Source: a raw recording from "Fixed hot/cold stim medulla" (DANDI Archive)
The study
Live larval zebrafish are imaged by two-photon microscopy while water flowing past them is warmed and cooled, to ask how neurons of the medulla represent hot and cold stimuli. Optical planes through the hindbrain were recorded one after another, each during its own run of the same temperature sequence.

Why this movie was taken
It is one plane (index 8) of many, from fish 71, 6 days post fertilisation, nac -/-; Elavl3-H2B:GCaMP6s, and was not chosen for what it shows. The indicator is in neuronal nuclei: each small spot is a nucleus, brighter when its neuron is active. One grey panel, 0.893 µm per pixel, aimed at the medulla; neighbouring regions may be included and the picture may be rotated or mirrored. It has 171 frames over 0-1068 s, each a 6.3 s average of 15 raw frames, so faster events are blurred. Approximate temperatures (°C): about 25 until 49 s; 21.5 by 89 s; 24.5 by 117 s; 28.7 by 177 s; 31.5 by 228 s; cooling from 306 s to 21.8 by 432 s and 20.1 by 507 s; warming from 524 s, 25.6 by 642 s, 29.5 by 668 s, 30.8 by 748 s; 26.8 by 814 s; 25.1 by 884 s; 20.7 by 952 s; warming from 981 s to 26.4 by 1024 s, then held. Contrast is fixed, gamma 0.75, with 0.8 px smoothing. Motion and bleaching are uncorrected; speckle is photon noise and the focal plane can drift.

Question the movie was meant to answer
Does nuclear calcium signal in this plane change with water temperature, and if so in which nuclei and when?

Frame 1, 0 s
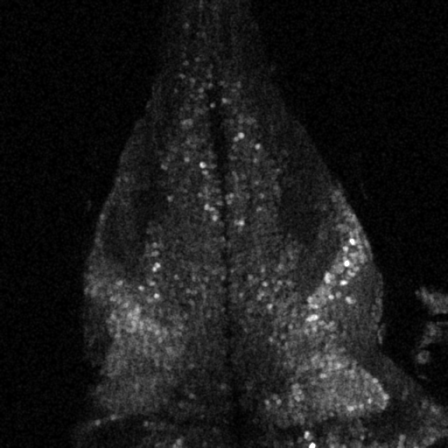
The medulla is the hindbrain's relay between sensory nerves and the motor circuits for swimming. In larval zebrafish, other work shows that trigeminal neurons sense water temperature and pass it to the hindbrain, where some cells follow the warmth or cold itself and others how fast it changes. This experiment warms and cools the water to ask which neurons here do either. When a neuron fires, calcium enters and spreads into its nucleus, where H2B-GCaMP6s brightens; the nuclear signal rises and falls over seconds, so it reports sustained firing rather than single spikes.

The tissue narrows at one end, probably toward the spinal cord, and broadens toward what is probably the rostral hindbrain. Columns of nuclei flank the dark midline seam, while the dark lateral zones are probably neuropil and fibre tracts, which hold few nuclei. Densely packed cells fill the broad rostrolateral flanks.

At about 25 °C, before the first change, most nuclei are dim, with scattered bright ones beside the midline and a brighter cluster along one lateral edge. These may be tonically active, but strong indicator expression would look the same in a single frame. The cluster's one-sidedness may likewise mean that the plane is tilted, cutting the two sides at different depths.

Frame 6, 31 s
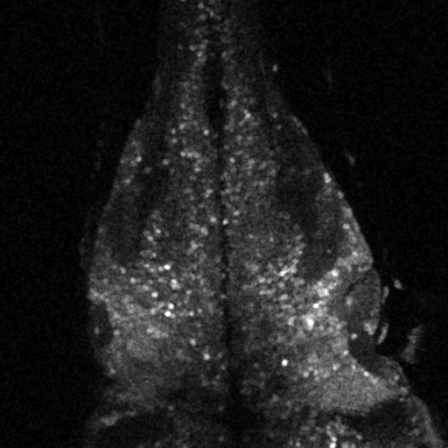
Neurons on both sides of the rostral medulla brighten together between 25 and 31 s, while the water is still held near 25 °C. This rise cannot be a response to the programmed temperature change and is probably spontaneous. Paired groups medial to the lateral neuropil light up in one 6 s step, while a bright nucleus further rostral stays steady and the surrounding tissue outline barely moves, so calcium entry is a better explanation than a new focal plane. Such bilateral recruitment would suit a swim attempt or an arousal shift, but no behaviour is recorded here. Caudal nuclei also sharpen at this moment, so a small tissue movement may contribute.

The changes before about 19 s are mostly a shift in depth: rounded lateral structures come into view and many nuclei are replaced. The one-sided bright cluster noted at 0 s loses its pattern during this shift, so it is weak evidence for lateralised activity.

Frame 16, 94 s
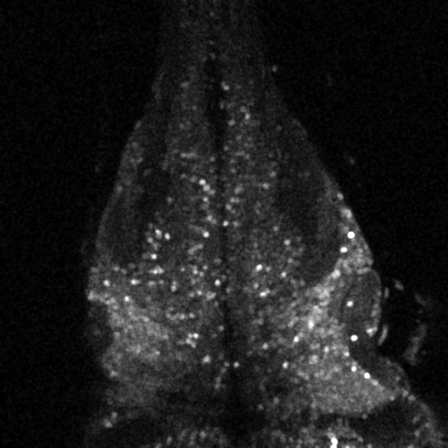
Cooling recruits neurons gradually and peaks in a brief, two-sided rise at the coldest moment. The burst at 31 s has faded by 44 s, before cooling starts, which supports a brief spontaneous event. Its caudal sharpening fades too, so movement may still have contributed.

From about 57 to 82 s, as the water cools, nuclei brighten along the lateral flanks, and a band on one side caudal to and within the rostrolateral mass rises steadily, to about 40% above its 44 s level by 88 s. These are candidate cold-responsive cells, perhaps driven by trigeminal input, but one cooling step cannot separate that from spontaneous activity. The group beside the lateral neuropil on one side was already bright at 44 s, so cooling did not start its activity.

At 88 s, near 21.6 °C, groups medial to both neuropils brighten together within one 6 s step, with one lateral edge, a row of nuclei near the rostral midline and the one-sided band. Most of this has eased by 94 s, as rewarming begins, although midline and lateral-edge nuclei stay bright; a rostral paramedian nucleus bright since 44 s dims. Landmark nuclei hold their places through 88 s, so the rise is probably neural: either a response to the coldest water or another synchronous event like that at 31 s. Slight depth drift could swap some nuclei by 94 s.

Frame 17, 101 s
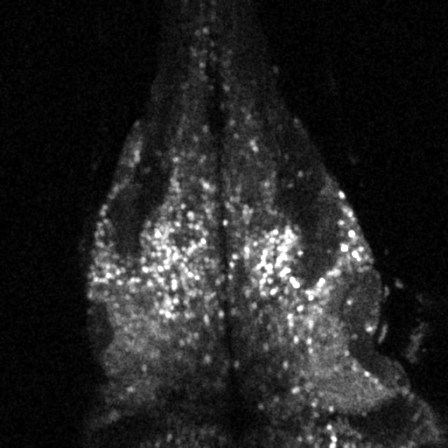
Large populations of neurons on both sides of the medulla become active together as the water begins to rewarm. Within one 6 s step, dense groups of nuclei medial to each lateral neuropil brighten, along with cells at the neuropil's rostral border and along both lateral edges. The paired groups lie roughly where the 31 s burst occurred but recruit many more cells. The rostrolateral cell masses brighten little, so this is not a uniform gain in signal.

The water is only about 1 °C above its minimum and still cool, so a warming-rate signal or a rebound after cooling is more plausible than a response to absolute heat. A spontaneous swim or arousal event could recruit the same cells, as at 31 s; later warming steps can test this.

Many midline nuclei bright at 94 s have already faded, faster than nuclear calcium usually clears, and the neuropil borders look different. A depth shift therefore probably contributes, which weakens my earlier reading of those cells as tracking temperature direction.

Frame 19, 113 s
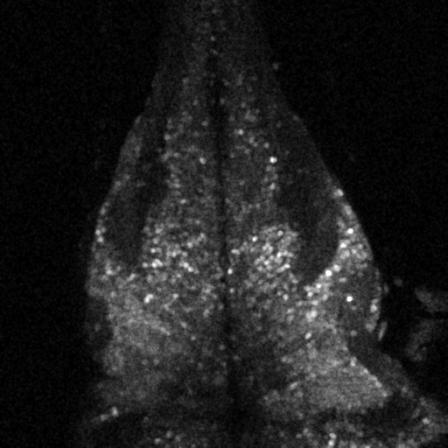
The paired medullary populations reach a peak near 107 s, probably because their neurons keep firing and calcium builds up in the nuclei. Dense groups medial to both lateral neuropils brighten further, as do columns running caudally from them. Many nuclei there and farther rostral are drawn out along the body axis at 107 s, which means the brain moved during that average. A swim attempt or struggle could both move the tissue and recruit these cells, so my 101 s preference for a warming-rate or rebound signal now looks too strong; thermal drive of that movement remains possible.

By 113 s the groups are much dimmer although the water is still warming, which argues against simple tracking of absolute temperature. However, nuclei have been replaced throughout the medulla and structures outside the brain look different, so a depth shift accounts for part of the loss, and the decay rate cannot be read here. The newly bright nucleus beside one neuropil may simply have entered the plane.

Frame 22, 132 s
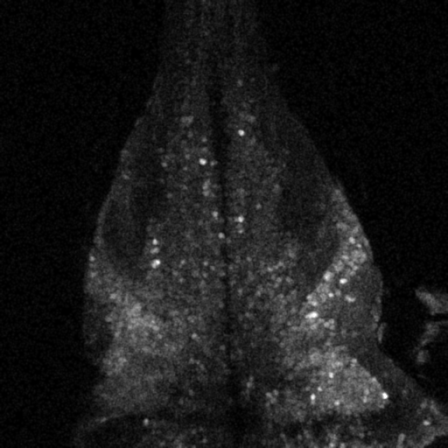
The broad medullary activation has ended, leaving sparse groups of active neurons while the water is held near 24.6 °C. The dense populations medial to both neuropils are mostly dim by 119 s and stay low through 132 s. They had already dimmed steeply by 113 s, while the water was still warming, so they followed neither its warming nor its temperature in this range. This strengthens the case for a brief event, such as a struggle, or a response only to the onset of rewarming. A further depth shift probably exaggerates the sudden drop by 119 s, but nuclear positions then largely hold.

Within this steadier plane, three nuclei beside one neuropil, two caudal paramedian nuclei and the cells along one lateral edge stay bright, consistent with sustained firing or strong expression. A one-sided rostral cluster near the midline lights up at 119-126 s and fades by 132 s, when a few nuclei in one rostrolateral mass, possibly cerebellar granule cells, brighten. Because the temperature is almost flat from 117 s, these late changes are more likely spontaneous than a response to warming, although a delayed effect of the step cannot be excluded.

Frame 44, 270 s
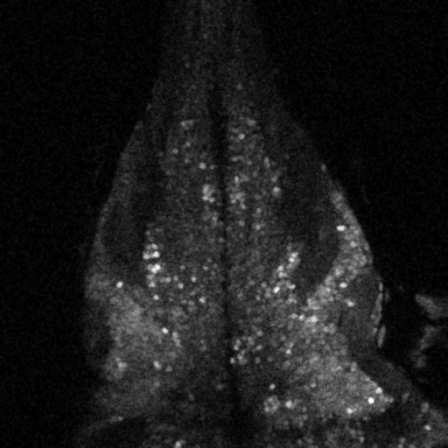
Warming above roughly 27 °C is accompanied by sustained activity in paired medullary groups. Neurons bordering both lateral neuropils are still dim at 157 s, begin to brighten at 163 s as the water passes about 26.5 °C, are clear by 170-176 s, and remain active through 270 s, after it has levelled off near 31 °C. Persistence on the plateau fits a warmth signal better than a pure warming-rate signal. The two sides nevertheless flicker together, with shared peaks at 176, 188 and 220 s and a lull around 201 s, so a common drive such as arousal or repeated swim attempts probably modulates them too.

Caudal paramedian columns, stronger on one side, and a one-sided rostral cluster beside the midline join over the same period. The dense rostrolateral masses show no matching overall rise, so recruitment is selective. The cells' silence up to about 25 °C suggests a threshold above that temperature.

Two caudal paramedian nuclei fade, but the rostral border and lateral structures also change, so slow depth drift may explain some gains and losses. The coming cooling will test whether these groups switch off.

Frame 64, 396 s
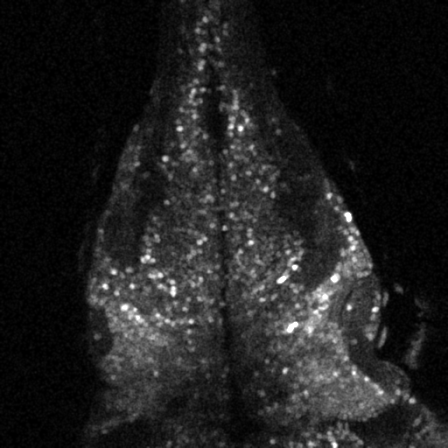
Neurons on both sides of the medulla are progressively recruited as the water cools, although a depth change blurs which warm-active cells switched off. The plane begins to drift at about 283 s, still on the hot plateau, and settles by about 330 s: a rounded lateral structure gains a clear outline, caudal nuclei appear and the paired midline clusters are replaced. The strips bordering both neuropils flicker rather than fade on the plateau; both dip at 289 s and are back at 295 s. They stay active to 346 s, near 30 °C, and are dimmer at 352-364 s in a steadier plane, but partly recover at 371 s, so the switch-off test gives only weak support for a warmth signal.

From 333 s several landmark nuclei hold their places, including bright ones beside one neuropil. Around them, caudal paramedian columns, lateral-edge cells and a band rostral to the opposite neuropil brighten gradually; the columns are fullest near 383-390 s and the band is still rising at 396 s, about half again above its 333 s level. As in the first cooling, this is scattered and slow, consistent with cold or cooling-rate input. At 396 s the water is near 25.9 °C, favouring the direction of change over absolute cold, but continuing drift could also bring in brighter nuclei. The strips beside both neuropils brighten again in this last step, in water too cool for their hot-water threshold.

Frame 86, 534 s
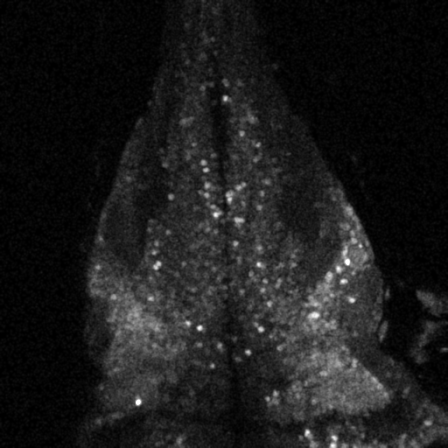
Neurons medial to both neuropils fire in two shared surges during fast cooling, then quieten as cooling slows, which fits a cooling-rate or adapting signal better than a steady cold signal. The first surge, at 402 s just after the fast ramp begins near 26 °C, also includes columns beside the caudal neuropil and is largely over by 408 s. The second builds to 440 s, near 21.6 °C, without the columns. By 490 s both groups are much dimmer although the water is colder still. A landmark nucleus beside one neuropil keeps its place as it fades, so some of this loss is probably neural. Such sharp two-sided surges could also reflect arousal or swim attempts.

The rostral band on one side and the rostrolateral mass behind it behave differently. They brighten gradually through the whole ramp, the band nearly doubling its 346 s level by 434-440 s, sink near 465 s, and stand out again at 484-509 s near 20 °C. Paramedian nuclei at the midline are also brightest at 490-509 s. Both are candidates for sustained cold, although the caudal columns vanish and return over the same dip, so tissue movement complicates it.

The widespread dimming at 534 s cannot be credited to rewarming: the rounded lateral structure changes shape and most nuclei are replaced, indicating a depth shift. Activity beside the neuropils during both heat and cooling makes my 270 s reading of a warmth signal too specific for this region.

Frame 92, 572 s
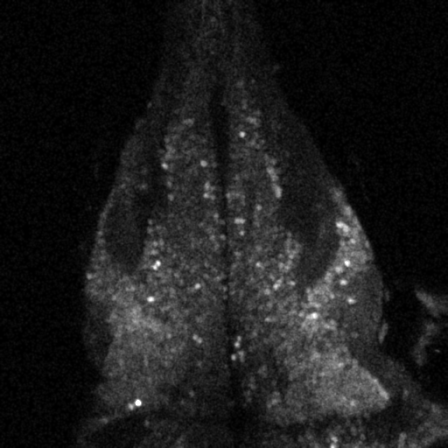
Most medullary neurons stay quiet through the fast part of rewarming, apart from a one-step brightening of paramedian cells. At 540 s, about 16 s into warming and near 22.5 °C, columns beside the midline brighten from the caudal medulla to its rostral part and are dim again by 547 s. Many landmark nuclei hold their places, but caudal nuclei appear and vanish within this single step, and some belong to the plane seen just before 534 s. A brief relapse of the focal plane, perhaps with a swim-related movement, therefore explains it at least as well as a burst of firing, whose nuclear calcium would clear more slowly.

Most medial cells then stay dim until 572 s, near 24.2 °C, when columns beside both caudal neuropils brighten, with a fainter rise in the groups medial to each neuropil. Those groups do not repeat the prompt 101 s activation although the water warmed at least as fast this time, which weakens a warming-onset or rebound explanation. Activity at 24 °C also argues against a purely high warmth threshold. The neuropil border and rounded lateral structure have changed again, so drift may exaggerate this late recruitment.

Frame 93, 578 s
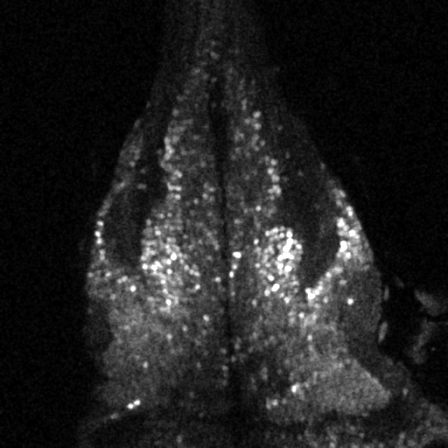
Dense populations medial to both neuropils, with cells lining the neuropil's rostral border and both lateral edges, switch on together within one 6 s step, near 24.3 °C. The columns beside the caudal neuropil, already brightening at 572 s, brighten further, while the dense rostrolateral masses do not, so recruitment is selective.

This closely resembles the 101 s activation, so my 572 s claim that these regions do not repeat it was premature. The two share little thermally: the first came about 12 s into warming, near 22.7 °C and little more than 1 °C above the minimum, whereas this one comes about 54 s after warming began, about 4 °C above the minimum, when the fast ramp is over and the water only drifts upward. No single temperature, amount of warming or delay from onset fits both. The bilateral synchrony suits a swim or struggle, perhaps made more likely by the changing water.

Several bright nuclei near the midline and beside one neuropil vanish while others appear nearby, too quickly for calcium clearance, so a depth shift contributes. Yet a few landmarks persist, and the columns and medial cells already faintly active at 572 s lie within the brightened groups, so much of the rise is probably neural.

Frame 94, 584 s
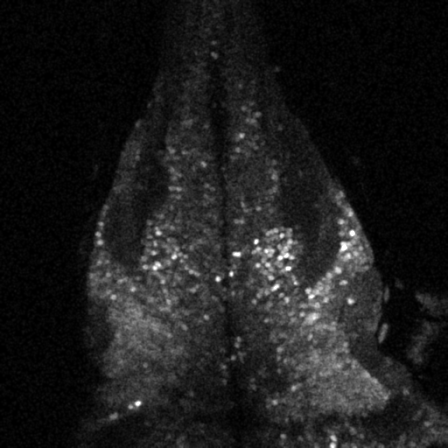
The medullary burst is already subsiding, although the water has barely changed and is still drifting upward near 24.5 °C, so these neurons fired briefly rather than following temperature. The columns beside the caudal neuropil fade most, to about 40% of their brightness, while the groups medial to both neuropils keep somewhat more and lose many of their active cells. The group that was stronger at 578 s keeps a bright core, and its neighbouring lateral edge stays active, so the decay is uneven.

Several nuclei in both groups and beside the midline hold their positions, so part of the decline is probably calcium clearing after firing slowed. Fine texture changes elsewhere, including the rostrolateral mass, so a small depth shift probably exaggerates it.

At 101 s the activation grew for another step before collapsing, whereas this one fades at once. The duration therefore varies from burst to burst while the stimulus changes little, which fits a brief swim or arousal event better than a transient response to a crossed temperature.

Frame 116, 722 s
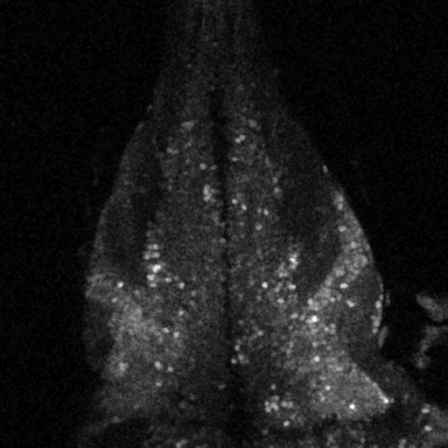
Neurons bordering both lateral neuropils become active again in hot water and stay active, unlike the cells in the brief burst, which has gone by about 597 s although the water keeps slowly warming. They are still dim at 653 s, near 27 °C, and begin to brighten on both sides at 660 s, near 28.3 °C. The first hot step recruited this region in a similar range, so the repeat supports a warmth-related input with a high threshold, perhaps relayed from trigeminal neurons. My 534 s dismissal of a warmth signal treated the region as one population; this narrow strip may be a separate warm-sensitive subset.

The rise is not smooth. Near 29.6 °C at 672 s, and again near 29.9 °C at 691 s, the strips flash with medial cells, most strongly on one side, and with columns beside the caudal neuropil, then drop back within a step. Only from about 697-704 s do both strips stay up, still fluctuating. Brief shared events, perhaps swim attempts in hot water, are therefore superimposed on the sustained activity.

A one-sided rostral cluster near the midline is bright at 616-641 s, near 25 °C, fades by 647 s and returns at 704-722 s. Scattered nuclei in the rostrolateral masses join by 722 s.

A bright nucleus at one neuropil's rostral border persists from 609 s, but nuclei are replaced around 672 and 691 s, so movement or drift may add to those flashes.

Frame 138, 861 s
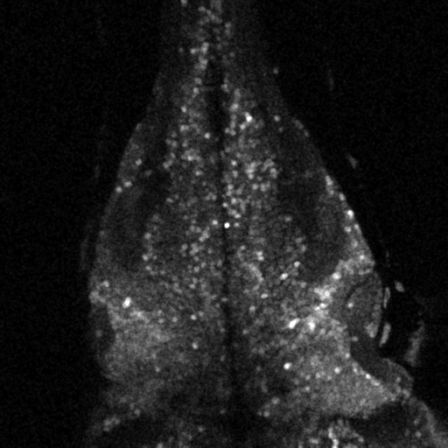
Neurons bordering both lateral neuropils quieten as the water cools, while caudal paramedian neurons become more active. The strips are bright from the 30.8 °C peak to 760 s, dim by 785 s, flash once more on both sides at 792 s, near 28 °C, and then dim through 861 s, near 25.7 °C. Several strip nuclei on one side hold their positions while fading after 792 s, so much of this is probably loss of firing followed by calcium clearance. This is a clearer switch-off than the first cooling gave and supports a high-threshold warm input. However, activity beside the neuropils near 26 °C at 396 s means warmth does not explain the whole region, and the flash at 792 s looks like another brief shared event.

Columns flanking the midline instead fill from about 779 to 823 s and then stay level to 861 s, repeating the scattered recruitment of the first cooling; a cooling-related input is a reasonable guess. A rostral group beside one neuropil stays bright from 792 s, so the changes are selective.

The rounded lateral structure reappears between 754 and 773 s, indicating a depth shift soon after cooling began, so earlier gains and part of the first dimming are unreliable. Later drift may also add caudal nuclei.

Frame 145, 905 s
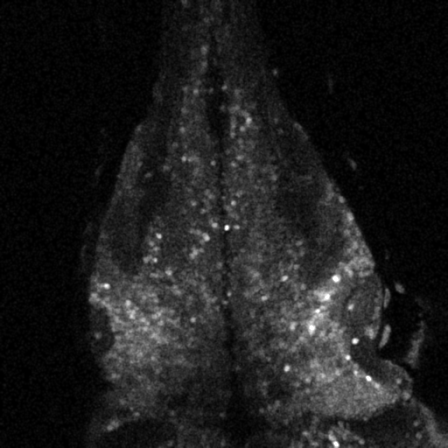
Caudal paramedian neurons fall quiet or leave the focal plane as the water hovers near 25 °C, and they do not return when cooling resumes. Their columns thin progressively between 861 and 880 s, starting while cooling is slow, which could fit a cooling-rate signal. But most remain dim at 905 s, when the water is cooling quickly again and is near 24 °C, so my 861 s guess of a cooling-related input is weakened. Nuclei near the spinal end blur into haze as they go, so a depth shift probably accounts for much of the loss.

Many nuclei rostral to one neuropil stand out only at 880 s and are gone by 892 s, too briefly to separate a burst from tissue movement.

A small group bordering that neuropil brightens by 880 s, before fast cooling resumes, and persists to 905 s with a neighbouring paramedian cluster. Their steady positions suggest sustained firing or strong expression, but their timing argues against a response to the renewed cooling. One nucleus at the midline behaves differently: bright to 880 s, it dims at 886-892 s and is bright again at 905 s in the same place, so it turns off and on, or moves slightly through focus, rather than firing steadily.

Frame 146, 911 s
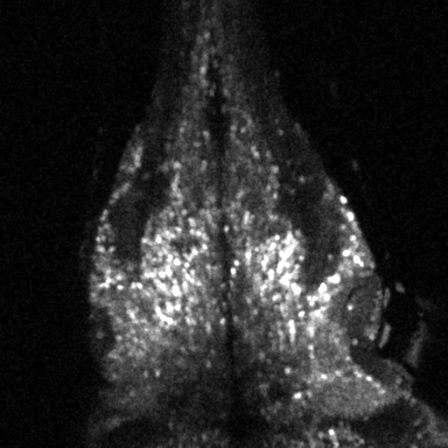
Large populations on both sides of the medulla fire together about 27 s into renewed fast cooling, probably near 23 °C. Within one 6 s step, dense groups medial to both neuropils brighten, with cells lining the neuropils' rostral borders, both lateral edges and columns running caudally, while the rostrolateral masses gain little.

This repeats the pattern of 101 and 578 s, but now as the temperature falls. The ensemble therefore does not require warming, whatever its onset, amount or crossing point. Many nuclei are drawn out along the body axis, as at 107 s, so the brain moved during this average. A shared swim or struggle command, perhaps provoked by cooling, is now the simplest explanation, though no behaviour is recorded.

The rounded lateral structure and its bright nucleus stay in place, so much of the rise is probably calcium entry. Changed midline nuclei and rostral texture suggest a small depth shift too.

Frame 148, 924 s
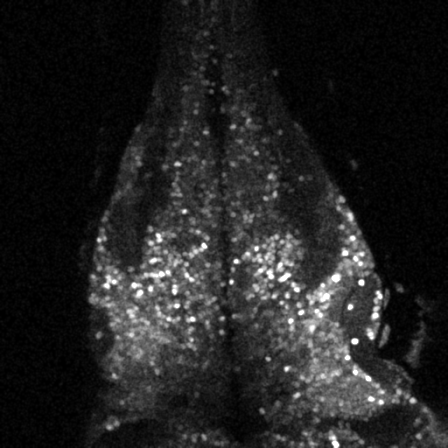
The burst peaks at 917 s and is subsiding by 924 s, although the water is still cooling through roughly 22.5 °C, so the ensemble does not follow falling temperature. Groups medial to both neuropils brighten further at 917 s, while most nuclei regain round outlines. The main movement has therefore probably ended, but nuclear calcium is still building, either from continued firing or from slow calcium entry into the nucleus. This two-step rise and rapid fall resembles 101-113 s more than 578-584 s, and supports a shared swim or struggle event over a steady cold signal.

By 924 s, the columns beside the caudal neuropil and one caudolateral edge group have faded most, while both medial groups keep many moderately bright cells. Paired nuclei beside the midline hold their places, so part of the decline is probably calcium clearance. However, new nuclei line the rounded lateral structure and the rostrolateral texture changes, so a depth shift exaggerates the loss and makes the rostrolateral brightening doubtful.

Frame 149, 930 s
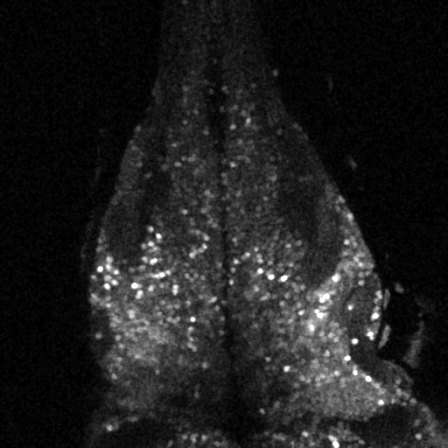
The burst ensemble is quietening unevenly as the water keeps cooling through about 22 °C, which again separates it from a steady cold or cooling signal. One group medial to the neuropil loses most of its moderately bright nuclei in this single step, leaving a few bright ones and a dimmer chain toward the midline. The opposite group keeps more active cells beside the neuropil, along with its curved paramedian row and neighbouring lateral-edge cluster. The columns beside the caudal neuropil have nearly disappeared.

Because many survivors hold their exact positions beside cells that fade, much of the decline is probably calcium clearing after firing stopped. The survivors may still be firing, have started with more calcium or express more indicator; some could be cold-driven, but six seconds cannot show that.

The nuclei lining the rounded lateral structure stay, so the plane is steadier than in the last step, but rostrolateral texture changes again and a small depth shift probably deepens the loss.

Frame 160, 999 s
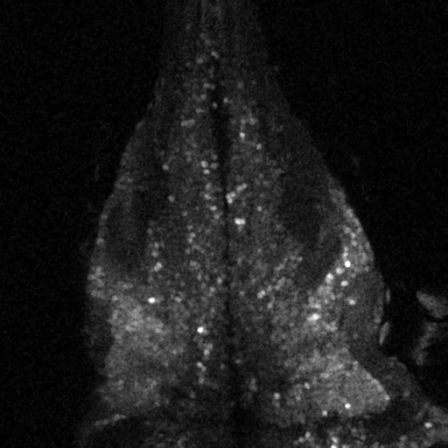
A small set of medullary neurons stays active through the coldest water after the burst clears. By 942 s, one lateral-edge group and much of both medial populations are dim. Yet a chain beside one neuropil, its curved paramedian row and a few opposite nuclei persist to 974 s in a steady plane, probably too long for leftover burst calcium. They fire on or express the indicator strongly.

Two nuclei flanking the midline instead brighten by 955-967 s, near 20.7 °C, and stay bright to 986 s. Like the paramedian cells at 490-509 s, they are candidates for sustained cold input.

The neuropil-side chain is dimmer by 986 s, as rewarming starts, but its disappearance by 999 s cannot be read as a switch-off: the rounded lateral structure loses its outline and most nuclei are replaced, so the plane shifted. No broad burst is visible there at 999 s, near 23 °C, which further weakens a fixed warming trigger, though the new depth limits that comparison.

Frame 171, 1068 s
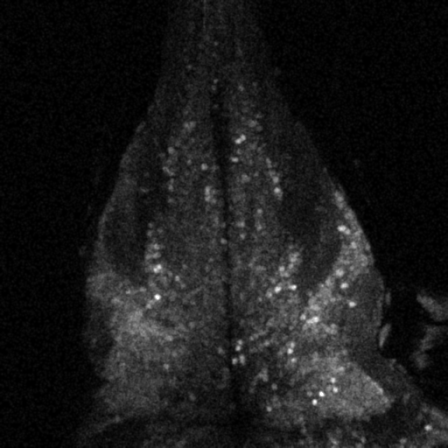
Neurons bordering and medial to both neuropils, with columns beside the caudal neuropil, brighten again by 1068 s, although the water has been held near 26.4 °C for over 40 s. They were mostly dim at 1055 s, and one side starts to rise at 1062 s. The pattern recalls the burst ensemble but is far weaker, and like the 31 s burst it needs no ongoing temperature change, which supports spontaneous or swim-related recruitment. A bright nucleus rostrolateral to one neuropil holds its place from 999 s, so part of the rise is probably neural. However, the lateral structures and many nuclei change between 1055 and 1068 s, so a depth shift in these last steps may account for much of it.

As warming ends, a few nuclei beside one neuropil and farther rostral brighten at 1024-1030 s and mostly fade by 1043 s, making them possible transient warming responders. A rostral midline cluster builds to about 1062 s, while nuclei in one rostrolateral mass, possibly granule cells, peak near 1043-1049 s in steady water.

Overall, two sets of cells follow temperature best here: the neuropil-bordering strips, repeatedly active in hot water and dimmer on cooling, and the one-sided rostral band with its rostrolateral mass, which brightened in each cold period. The synchronous bursts follow no single temperature or direction.

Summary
The medulla relays sensory input to swimming circuits. Other work shows that trigeminal neurons supply it with temperature information. Here, brightness of nuclear H2B-GCaMP6s reports firing sustained over seconds.

Two kinds of activity stand out. In brief bursts, neurons on both sides fire together: dense groups medial to each lateral neuropil, columns running caudally, and cells at both lateral edges. Strong bursts begin at 101, 578 and 911 s and mostly subside within about 6-20 s. Weaker shared surges occur at held temperature (31 s), at the first cold minimum (88 s), in fast cooling (402, 440 s) and in hot water (672, 792 s). Drawn-out nuclei at 107 and 911 s show brain movement, so a swim or struggle is a likely cause.

Slower activity builds in smaller sets. Strips bordering the neuropils come on at 163-170 s and 660 s and stay up, flickering, in hot water. A one-sided rostral band and its rostrolateral mass brighten as the water cools. Repeated depth shifts replace many nuclei.

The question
Partly, with two candidates.

Warm: the strips start near 26.5 and 28.3 °C in the two hot steps and run 30-50% above their level at 25 °C in a broadly similar plane, dimming by 861 s in the second cooling. The neighbouring plane's run crosses much the same depth at 25 °C, and there the matching cells are dim; they are not simply cells that come into focus. They also join the shared surges in cool water at 402 and 440 s.

Cold: the one-sided rostral band brightens in each cold period (to 88, 434-440 and 484-509 s, and after 905 s) and nearly doubles between 346 and 434 s. The same region is brighter in cold water in the neighbouring plane. Two midline nuclei are bright at 490-509 and again at 967-986 s, in the same places, but one was also bright near 25 °C.

The bursts do not encode one temperature or direction: 101 s falls in fast warming at 22.7 °C, 578 s in slow drift at 24.3 °C, 911 s in cooling, 31 s in a hold.

The main limit is focus. The plane switches with the thermal cycle: one depth after each rewarming (about 119, 534, 999 s), another once the hot water begins to cool (settling about 330 and 773 s). Temperature-linked focus changes can mimic tuning, most of all in the caudal paramedian columns.

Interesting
1. A recurring bilateral ensemble reuses much the same anatomical groups whatever the water is doing. It may carry a shared motor or arousal command. I am confident in the pattern, only moderately in the cause. Tail tracking, then repeating under paralysis with motor-nerve recording, would separate a command from movement artefact.

2. Narrow longitudinal columns beside the caudal neuropil join the bursts with their own timing. They brighten a step early at 572 s and fade first at 584 s, but do not fade clearly earlier than the medial groups at 113 s, and only slightly at 924 s. Hindbrain neurons lie in columns ordered by structure and function, some of them glycinergic (PMC4978520), so each may be one cell class. I am sure of the columns, unsure of a fixed order. Faster volumetric imaging with glutamatergic or glycinergic markers would test this.

3. Scattered nuclei in one rostrolateral mass brighten near 132, 276, 635 and 1043 s, at 25 to 31 °C, while that mass stays mostly quiet in the 578 s burst. Their timing follows neither temperature nor the bursts. They may be sparsely active cerebellar granule cells. My confidence is low. A granule-cell marker and repeated, depth-corrected trials would test it.

